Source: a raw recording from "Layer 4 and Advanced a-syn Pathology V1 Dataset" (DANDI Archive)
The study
Alpha-synuclein preformed fibrils, which seed Lewy-like aggregates, were injected into mouse primary visual cortex (V1), and neuronal calcium was imaged there in vivo. Layer 4 was followed 3-6 months after injection in Scnn1a-Cre:GCaMP8s mice; other mice were imaged at an advanced stage.

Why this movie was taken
It is one of many runs collected to follow V1 activity; this is a spontaneous run, 5 months after injection. The file does not say whether this mouse got fibrils or was a control. Two-photon imaging of GCaMP8s, targeted mainly to layer 4 excitatory neurons; it brightens when they fire and does not label aggregates. Left: fluorescence, fixed contrast. Right: same field, dF/F against each pixel's 30th percentile in this clip, black 0% to white +75%; fine speckle is noise, embossed edges are tissue motion. Single imaging plane, 10 Hz raw; 4 raw frames averaged per movie frame, so 0.4 s each, 150 frames, 0 to 59.6 s, cut from a longer run. Frames were rigidly aligned (up to 2 px), smoothed and downsized; bleaching is uncorrected. No scale is recorded; the view may be rotated or mirrored.

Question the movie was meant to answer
Which neurons in this field change in calcium during a spontaneous run, when, and are the changes isolated or shared?

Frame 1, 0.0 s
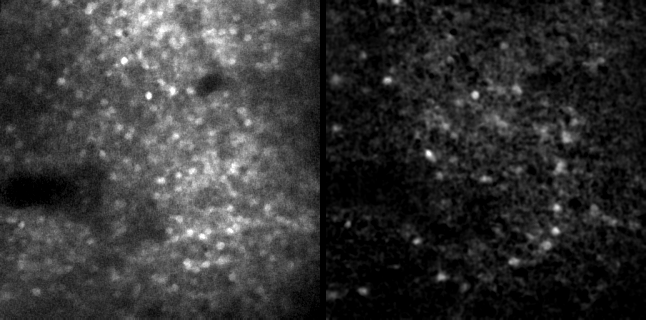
Excitatory neurons of mouse V1, mainly layer 4, fill this plane as small, closely packed cell bodies within a haze of GCaMP8s-filled dendrites and axons (neuropil). Layer 4 normally receives visual thalamic input and passes it to other layers, but without a presented stimulus its firing reflects recurrent cortical drive, ongoing thalamic input and the animal's arousal state. Each spike opens voltage-gated calcium channels; GCaMP8s binds the incoming calcium and brightens, then fades as calcium is pumped out. The dark, soma-free patches are probably blood vessels or their shadows. Alpha-synuclein aggregates can disturb synapses and excitability in other work, but they are unlabelled here and this mouse's treatment is unknown.

At the start, the network is sparsely active. A scattered minority of neurons sits above its own low baseline, strongest in one cell on the vessel-ward side of the field and another near the smaller dark patch, and several somata among the bright lower group are also raised. Faint, broader elevation between cells may be neuropil activity or out-of-focus neurons. Many cells bright in raw fluorescence show little dF/F, so their brightness probably reflects expression or resting calcium. One frame cannot show whether these elevations are beginning, decaying or shared.

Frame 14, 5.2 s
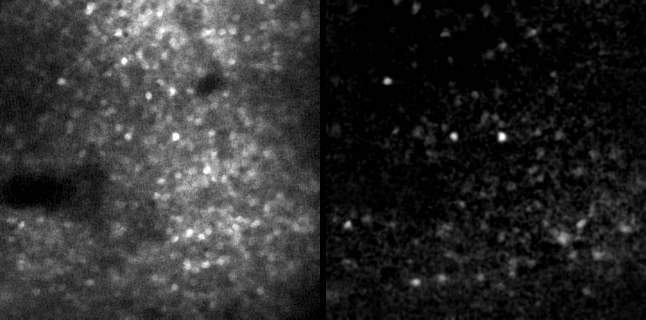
The network moves from one sparse set of active neurons to another, with two brief, widely shared rises on the way. Neuropil lifts through mid-field and the lower group at 0.8 s together with a lower-edge neuron, then falls, and most of the field is quiet by 1.6 s. The strongest vessel-ward cell fades gradually over the same time, so its first-frame signal was a decaying transient. Near 2.4 s neuropil rises broadly again while separate somata light up together: two mid-field cells, a small lower-edge cluster, a cell below the large vessel and, by 2.8 s, one between that vessel and the far bright group. Both rises probably reflect short surges of common recurrent, thalamic or arousal-related drive, although a slight sideways tissue shift at 0.8 s, reversed by 2.0 s, could add to the diffuse part.

The cells then diverge. One of the mid-field pair decays steadily to about a third of its peak by 4.4 s and the lower cluster declines, while its partner stays bright to 5.2 s, joined by a neighbour on its vessel side that climbs to a peak near 4.0 s. GCaMP8s normally decays within about a second, so these two are probably firing repeatedly, as is the cell below the vessel. Weak, patchy activity develops late at the lower far side from the vessel.

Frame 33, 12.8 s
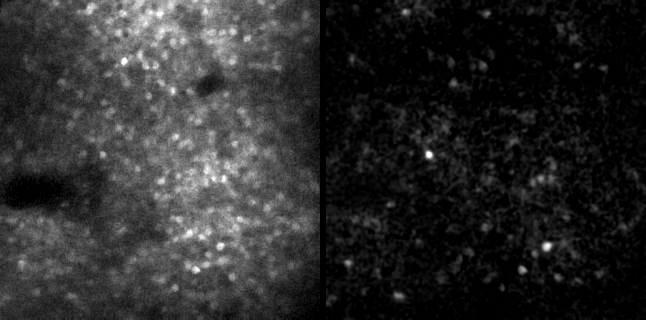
The network alternates broad, brief drive with one local, shared burst. At 8.0 s neuropil rises across the whole field, strongest in the lower group, yet recruits few somata, so much of it may be subthreshold or out-of-plane activity. Near 10.4 s a row of four neighbouring neurons in the bright lower group lights up strongly, with weaker neighbours and a halo of raised neuropil; the outermost cell is already bright at 10.0 s. The earlier mid-field pair has mostly faded by 7.6 s, so it does not lead visibly into this burst. The discrete somata brighten in raw fluorescence without embossed edges, which favours firing over motion. By 11.2 s neuropil has dropped everywhere while the row is still decaying, so the halo was briefer than the somatic calcium signals. Neuropil then lifts again at 12.0 s, mainly in the far group and mid-field.

Membership is flexible. One cell of the row is already active at 7.2-8.4 s, joins the burst and is bright again at 12.8 s, when most partners have faded. A cell beyond the large vessel's tip peaks separately at 8.8 and 12.8 s, and one below the vessel is raised from 6.4 s onward, so it is probably firing repeatedly.

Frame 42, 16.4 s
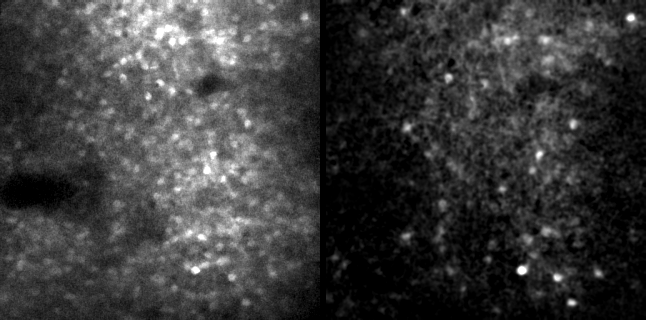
The network shifts from small, separately timed groups to a sustained regional rise. In mid-field, one neuron fires strongly by 13.6 s, stays bright through 14.8 s and is still decaying at 16.0 s. Three weaker neighbours, already slightly raised at 12.8 s, brighten alongside it, probably through shared local input. The cell beyond the vessel tip fades meanwhile, and one below the vessel peaks near 14.0 s. A bright-lower-group neuron rises by 14.4 s and remains strong to 16.4 s, longer than one brief GCaMP8s transient should last, so it is probably firing repeatedly.

Neuropil first rises across nearly the whole field, at 14.0 and again at 14.8 s. By 15.2 s it has collapsed in mid-field and the lower group but persists at the far end beyond the smaller dark patch; it strengthens there by 16.0 s and extends into mid-field by 16.4 s, when scattered somata there light up. The far end therefore keeps the shared activity after other regions drop out, then appears to pass or share it outward. The smaller dark patch and large-vessel side stay low, which argues against a uniform brightness change; slight tissue motion may contribute.

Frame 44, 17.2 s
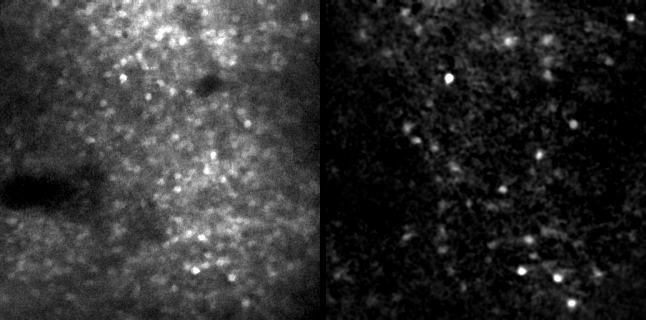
The shared surge subsides while a scattered set of neurons keeps firing. Neuropil drops first in mid-field (16.8 s), lingers at the far end, and is low over most of the field by 17.2 s. The far end therefore both preceded and outlasted mid-field, which fits sustained drive there that briefly extended outward better than a wave that passed through.

The clearest recruit lies on the vessel-ward edge of the far bright group: already raised at 16.4 s, it climbs steeply by 16.8 s and stays strong at 17.2 s, also brightening in raw fluorescence, probably from a burst of spikes late in the surge. Several weaker cells along the vessel-side margin of mid-field also rise. In the lower group, the long-active neuron starts to dim while a neighbour strengthens and another remains bright. One mid-field cell persists as its close neighbour fades by 16.8 s. Shared drive was probably brief, with each cell's own spiking and slow calcium clearance setting its duration.

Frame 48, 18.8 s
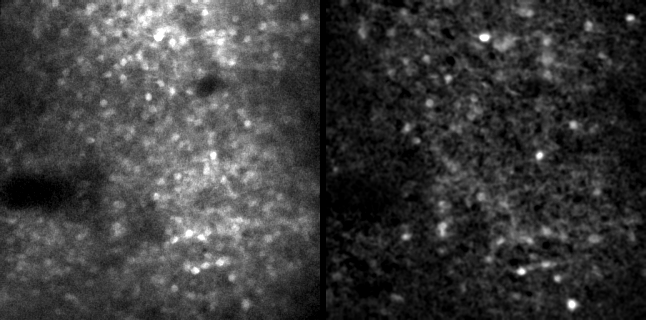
Shared drive dips only partly, then a second broad rise begins, again stronger first at the far end. Neuropil is lowest in mid-field near 17.6 s but stays modestly raised at the far end and in the lower group; it lifts around the far bright group by 18.0-18.4 s and through mid-field and the lower group by 18.8 s. Repeating this order about 2.5 s after the last surge suggests recurring common drive that engages the far end more readily. The tissue is displaced very slightly throughout, and faint edges near the smaller dark patch at 18.8 s mean motion may add to the haze.

Individual neurons respond differently. The cell that fired late in the last surge fades steadily after 17.6 s, as expected when spiking stops and calcium is cleared. A different far-group neuron begins to rise at 18.4 s and lights up strongly at 18.8 s, and the persistent mid-field cell, dimming until 18.4 s, rebrightens with the rise, so it probably fired again; its lower neighbour fades without recovering. Somata beyond the large vessel's tip also brighten. One lower-edge neuron stays bright throughout, probably firing repeatedly through the dip.

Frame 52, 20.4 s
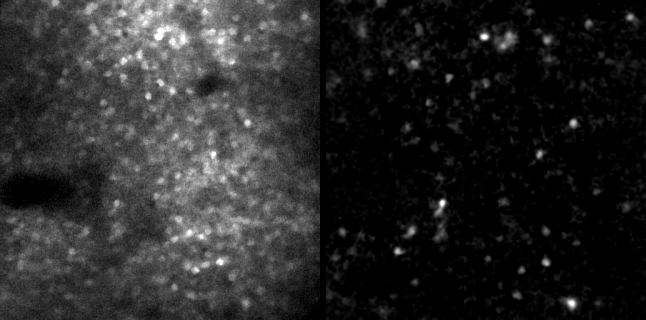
The second shared surge ends in steps, while individual neurons fire on their own schedules. Neuropil falls by 19.2 s, lingering mostly from mid-field to the lower group, then rises again around the far bright group at 20.0 s and drops almost everywhere by 20.4 s. The far end thus re-engages on its own, supporting recurring regional drive over a single travelling wave. A small sideways tissue shift at 19.2 s makes weak changes at that step unreliable, but none accompanies the loss at 20.4 s, and bright somata persist through it.

By 19.6 s a neuron beyond the large vessel's tip lights up strongly and one below the vessel strengthens, joined by a third nearby by 20.0 s. This is a small, staggered local group, possibly sharing input. A loose far-group cluster peaks at 20.0 s beside the neuron recruited at 18.8 s, which stays bright and so is probably firing repeatedly. The persistent mid-field cell dims to about half its strength by 20.4 s, while a cell farther from the vessel, active on and off since 16.4 s, rebrightens at 20.0 s. The lower-edge neuron remains active.

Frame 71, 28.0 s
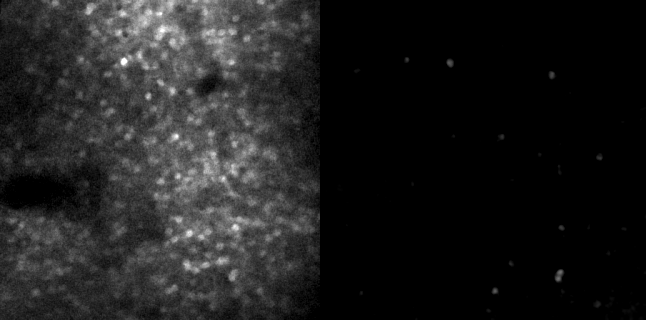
The network alternates between broad activity and near-silence while small sets of neurons fire on their own schedules. At 21.6 s neuropil rises modestly in the lower half and on the large-vessel side while the far end stays low, so common drive does not always reach the far end first. Several lower-group neurons join, while the lower-edge neuron dims and is near baseline by 24.0 s. Neuropil then stays very low from 22.0 to 23.2 s, the longest quiet spell so far, although a small sideways tissue shift in these frames may exaggerate it. After a weak, brief lift at 23.6 s, the next broad rise comes at 24.8-25.2 s, strongest at first in the lower group; it falls there by 25.6 s and returns weakly in mid-field and the lower group at 26.4-27.2 s.

Two somata fire most strongly with that rise: one far-group neuron, down to about half by 26.8 s, and a lower-group soma abutting one active at 21.6 s. The lower soma stays bright to 26.8 s, probably through repeated spiking; at 28.0 s the touching pair resolves as two weak signals. The mid-field cell that was dimming at 20.4 s fires again at 24.8 s.

At 28.0 s fluorescence falls by about 15% over nearly the whole field for a single frame. Cells keep their places and their contrast drops less than the diffuse light, so a collapse of neuropil activity is more likely than a shift or a uniform brightness change alone.

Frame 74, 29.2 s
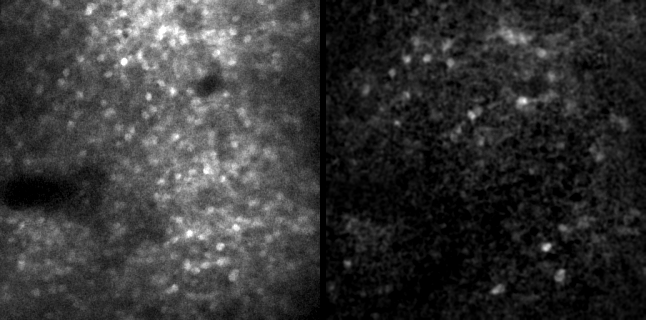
The network comes out of the lull with another far-end-led rise, the order seen in the two surges before 20 s. At 28.4 s only scattered somata are weakly raised. By 28.8 s neuropil lifts around the far bright group while mid-field and the lower group stay dark, and by 29.2 s discrete neurons stand out at the far end as weaker neuropil appears elsewhere. The strongest lies just beside the smaller dark patch, with a fainter touching pair nearer mid-field. On the group's large-vessel side, a newly raised soma joins two that were already weakly active at 28.0 s. This staggered recruitment probably reflects shared regional input to which each cell responds at its own threshold.

One lower-group neuron also climbs from 28.8 to 29.2 s and brightens in raw fluorescence, although neuropil around it stays low, so its firing looks locally driven. The formerly touching pair below it remains raised.

The arrangement of cells and processes is as stable through this recovery as in neighbouring frames, and the haze returns in one region before the others, so no focus shift is evident and regional neuropil activity is the likelier source.

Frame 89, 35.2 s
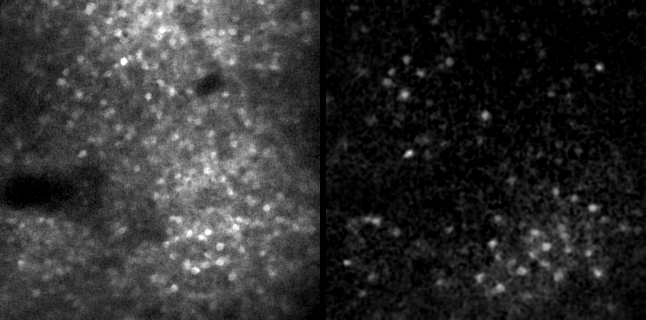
The network combines repeated field-wide drive with local groups firing in turn. The far-end rise does build, reaching the whole field at 29.6 s, but by 30.4 s neuropil is low again and few somata remain active. A second broad rise at 30.8-31.2 s reaches even the large-vessel side. A far-group neuron lights up with a thin process, probably a dendrite filled with calcium by back-propagating spikes. The process dims by 32.0 s while the soma stays bright, as expected if thin branches clear calcium faster.

Two strong neurons, in lower mid-field and the lower group, each gain a bright neighbour by 32.0 s. At 32.8-33.2 s a cluster on the far group's vessel-ward edge peaks together, on a neuropil rise confined mostly to the far end and vessel side, then fades; several of its cells had been weakly active for seconds, so shared regional input probably synchronised neurons that were already close to firing. A brief field-wide rise follows at 34.0 s. By 35.2 s the lower group rises as many moderate somata in a neuropil halo while far-end neuropil is at baseline, so local drive can arise there independently. One mid-field neuron stays active from 31.2 s, probably through repeated spiking, and a cell beyond the vessel tip dims, then rebrightens.

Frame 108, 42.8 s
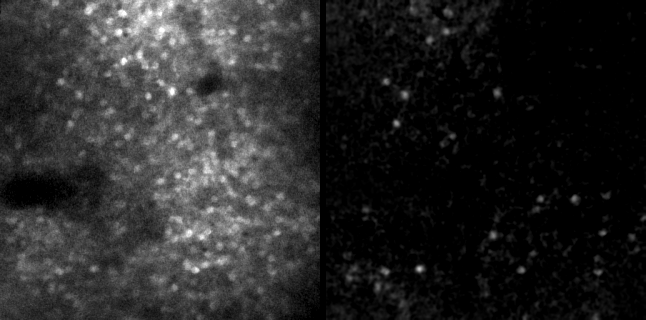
The network cycles through quiet and brief field-wide drive, and each return recruits a different small set of cells. The lower-group rise, still strong at 35.6 s, fades by 36.8 s after weak neuropil lifts around the smaller dark patch. At 37.6 s the whole field is nearly dark, with the cell pattern unchanged, so this is probably a drop in shared activity. Neuropil then rises everywhere within one frame, at 38.0 s and again at 39.6 s.

One lower-group neuron active at 35.2 s refires with the first of these rises and stays bright to 38.8 s. With the second, two of its neighbours, a third lower-group cell and one at that group's outer margin light up strongly inside a neuropil halo. By 40.4 s the halo has gone while the somata are still bright, so shared input probably triggered the burst and slower somatic calcium clearance, or a few further spikes, outlasted it. By 41.6 s the inner pair is decaying, the outer cell stays bright, and a cell near it, active since 38.0 s, peaks. Two neurons between the far group and large vessel also brighten, one of which was already active at 35.2 s. Most are fading by 42.8 s.

A neuron below the vessel stays raised from 38.0 to 42.8 s and another beside the smaller dark patch is raised in every frame from 36.4 s, probably through repeated firing.

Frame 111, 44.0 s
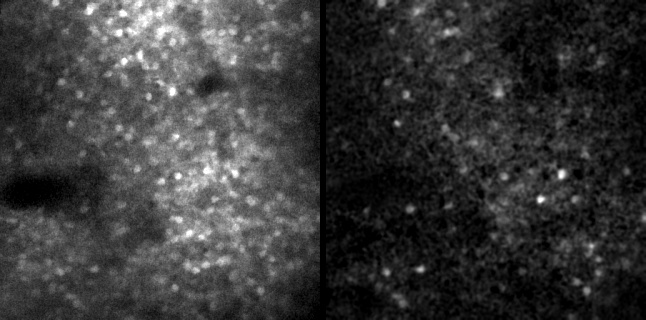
The network comes out of near-silence with a shared rise across most of the field in two steps. Neuropil lifts together in the far group, mid-field and the lower group at 43.2 s, slightly strongest in mid-field, dips at 43.6 s except in mid-field, and returns more strongly at 44.0 s. The far end neither leads nor clearly follows this time, so no fixed region starts these rises. The cells keep their pattern through the dark frames at 42.0-42.8 s, so no focus shift is evident and the recovery is probably neuropil activity.

Selective firing is clearer. Between mid-field and the lower group, one weakly active neuron jumps to strong at 43.2 s and stays bright to 44.0 s, probably through repeated spiking. A neighbour lights up with it but fades steadily, consistent with a brief burst. A third cell, faint at 43.6 s, brightens steeply at 44.0 s, also in raw fluorescence. Shared input probably reaches all three, with spike timing set cell by cell.

The neuron beside the smaller dark patch dims, then rebrightens with the second rise, suggesting renewed firing. The pair between far group and large vessel and the cell below the vessel stay raised but are dimmer.

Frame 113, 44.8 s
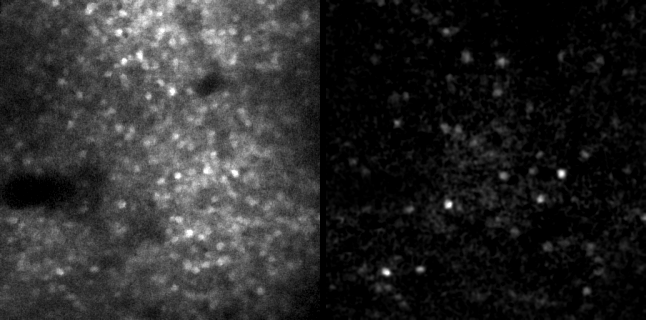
The shared rise ends while a few neurons start late or keep firing. At 44.4 s neuropil is still raised from the far group through mid-field, but by 44.8 s it has collapsed to a faint mid-field remnant. The pattern of cells holds through this darkening, so it probably reflects falling shared activity and not a focus shift.

A neuron beyond the large vessel's tip, modestly raised at 44.0 s, lights up steeply by 44.4 s and stays strong at 44.8 s, also in raw fluorescence. A cell below the vessel, weakly and intermittently active before, brightens steeply over the same steps. Both switch on at the tail of the shared rise, with some neuropil still raised around them, then stay bright when it has gone. They may have crossed threshold late on common input and gone on firing through their own inputs or excitability; their shared timing could also be chance. The below-vessel cell's longer-active neighbour dims, so the two are not locked together.

Of the two strongest neurons between mid-field and the lower group, one stays bright, probably through repeated spiking, while the other decays. The cell beside the smaller dark patch also fades.

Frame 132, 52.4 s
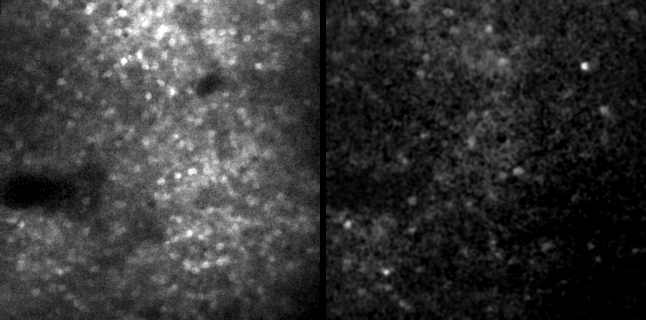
The network passes through short quiet spells separated by shared rises, while one neuron fires through all of them. The strong neurons beyond the vessel tip and between mid-field and the lower group have mostly faded by 46.0 s, when one of the pair between the far group and large vessel flares briefly beside its weaker partner. Neuropil is low at 47.2 s, rises briefly at 47.6 s at the far end and below the vessel, then falls to its lowest at 49.2 s. The below-vessel neuron that switched on at 44.4 s stays strong through all of this until 51.2 s and rebrightens at 47.6 s, so it is probably firing repeatedly; its neighbour, raised since 38.0 s, fades slowly.

Activity persists around that neuron in the lull: a cell toward the lower edge is raised from 48.0 s. The broad recovery starts at the far end at 49.6 s, spreads through the field by 50.0-50.8 s, and a cell just below the vessel fires at 50.0 s. By 51.2 s a far-group neuron fires and then fades. Neuropil collapses again at 51.6-52.0 s except below the vessel, then returns at 52.4 s at the far end, in mid-field and below the vessel, but not on the lower side farthest from the vessel. A neuron beyond the smaller dark patch, bright at 51.2 s, dips and fires again with this rise. The cell pattern stays steady throughout, so these regional differences are probably neuronal.

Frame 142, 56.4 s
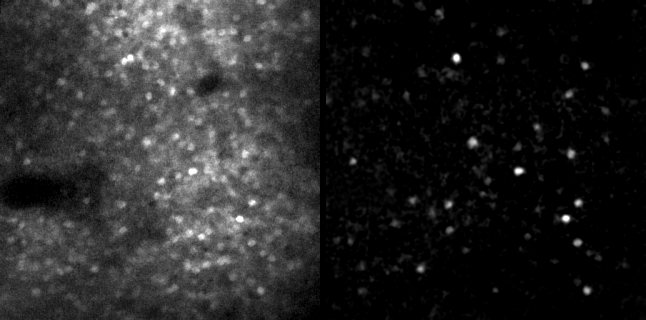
The network combines strong, sustained firing in scattered neurons with two further field-wide rises. The far-end haze shrinks by 53.2 s around one modestly active soma, while the below-vessel neurons fade. Neuropil then rises across the field at 54.0 s and again, more strongly, at 56.0 s, falling almost everywhere by 56.4 s. A neuron on the far group's vessel-ward edge rises from 53.6 s, and a mid-field cell strengthens with the rise at 54.0 s. Both stay very bright through 56.4 s and brighten in raw fluorescence, so they are probably firing repeatedly, well beyond the shared drive. Being so far apart, they could share input or simply overlap by chance.

On the side of the lower group farthest from the vessel, one neuron is strong by 53.6 s and stays so until it dims at 56.4 s; an adjacent neuron lights up steeply at 56.0 s. Two neurons beyond the large vessel's tip are active from 54.0 s and decay slowly. Several other mid-field and lower somata also switch on at 56.0 s, with the field-wide rise, and remain bright at 56.4 s after neuropil has dropped. Common input probably recruited them together, while their calcium outlasted it. The cells keep their pattern through the final darkening, so no focus shift is evident.

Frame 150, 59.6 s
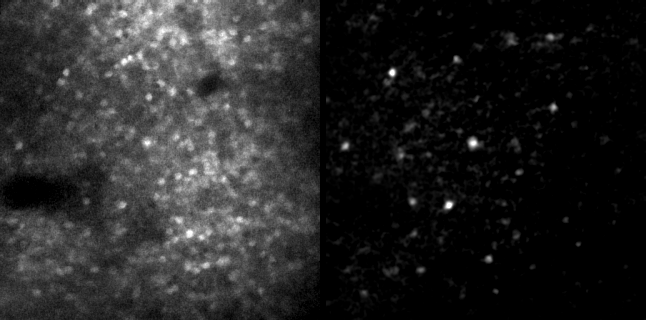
The network replaces one sparse active set with another, and activity moves from the lower group's outer side toward the large-vessel side. Neuropil is very low at 56.8-57.2 s, and the outer lower-group neurons are down to about half by 57.6 s. The long-active neuron on the far group's edge and its distant mid-field counterpart also dim, slowly and with a partial rebound at 58.0 s, to 59.6 s, as expected if spiking tapers off before calcium is cleared.

A second mid-field neuron, nearer the vessel, dips at 56.8 s, then climbs to a strong plateau from 58.0 s, probably through renewed repeated firing. A neuron between the far group and large vessel rises steeply from 58.0 to 59.2 s, and one beside the vessel becomes strong by 59.2 s. The cell beyond its tip rebrightens from 59.2 s. A far-end neuron past the smaller dark patch flares only near 58.4 s.

Neuropil rises broadly at 58.0 s, when several of these cells start or rebrighten, and more weakly on the vessel side at 59.2 s, collapsing between. Embossed edges at 59.2 s implicate motion, so that second rise is insecure. The clip therefore ends as it ran, with brief shared drive overlaid on mostly staggered, individual firing.

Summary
Excitatory neurons of V1, mainly in layer 4, fire here without a presented stimulus, probably driven by recurrent, thalamic and arousal-related input. GCaMP8s brightens as spikes admit calcium and dims as it is cleared, so a soma that stays bright for seconds is probably firing repeatedly.

Somatic firing stayed sparse, and the active set kept changing: the strongest cells at 0, 17.2, 29.2, 44.0 and 59.6 s are largely different. Neuropil, in contrast, rose and fell together over much of the field throughout the minute, in brief rises every few seconds (for example 2.4, 8.0, 14.8, 16.4, 18.8, 24.8, 29.6, 31.2, 38.0, 39.6, 44.0, 47.6, 50.4, 52.4, 54.0, 56.0 and 58.0 s). Between them fluorescence dropped almost everywhere for one to a few frames, longest at 22.0-23.2 s and deepest at 28.0 s (about 15% below baseline). In other V1 work, neuropil fluctuations are likewise far more coherent across the tissue than cell bodies are (PMC5519560). Two local bursts stood out in the lower group, near 10.4 and 39.6 s. Small sideways shifts near 0.8-2.0, 19.2, 22-23 and 59.2 s limit weak signals there. Elsewhere the cell pattern held, and in most deep drops cell contrast fell less than the diffuse light, so a focus shift is not evident and a uniform brightness change cannot be the whole cause.

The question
The movie answers this partly. Changes are both isolated and shared. Soma onsets fall with rising neuropil more often than expected by chance, but about three quarters occur outside the steepest rises, so shared drive explains only a minority of individual timings. Sustained individual firing is clearest in the below-vessel neuron (44.4-51.2 s, through the lull at 49.2 s), the far-group edge neuron (16.4-18.8 s) and the far-edge and mid-field neurons (53.6-56.8 s). Local sharing is clearest in the lower-group row at 10.4 s and four lower neurons at 39.6 s. Field-wide sharing is clear in neuropil, though out-of-focus light makes its size uncertain. Which somata fire, and roughly when, is secure for strong cells; weak cells, spike counts and true synchrony are not. One minute without treatment identity cannot show any effect of alpha-synuclein.

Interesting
1. The far bright group led or outlasted several shared rises (15.2-16.0, 18.0, 28.8, 49.6 s), but not those at 24.8, 38.0 or 43.2 s. On average it was only slightly ahead of the rest of the field, and another run from the same mouse showed no such lead. It may be a favoured but not obligatory entry point for common input. Confidence is low. Longer recordings with a calcium-independent reference channel, pupil and running would test it.

2. Both local lower-group bursts (10.4 and 39.6 s) began inside a neuropil halo that vanished within about 0.8 s, while the somata stayed bright longer. Brief shared input may trigger such groups, with each cell's own spiking and calcium clearance setting the duration. Confidence is moderate for the order and low for the cause, because out-of-plane cells could contribute. Faster volumetric imaging and holographic stimulation of burst members could separate shared input from local recurrence.

3. A below-vessel neuron stayed strong from 44.4 to 51.2 s, through near-silence, beside a neighbour raised from 38.0 s. Sustained firing is more likely than one transient (moderate confidence), but its cause, including altered excitability or slow calcium clearance, is unknown. Targeted patch recording, then post hoc phosphorylated alpha-synuclein staining across fibril and control mice, would test whether such cells relate to pathology.

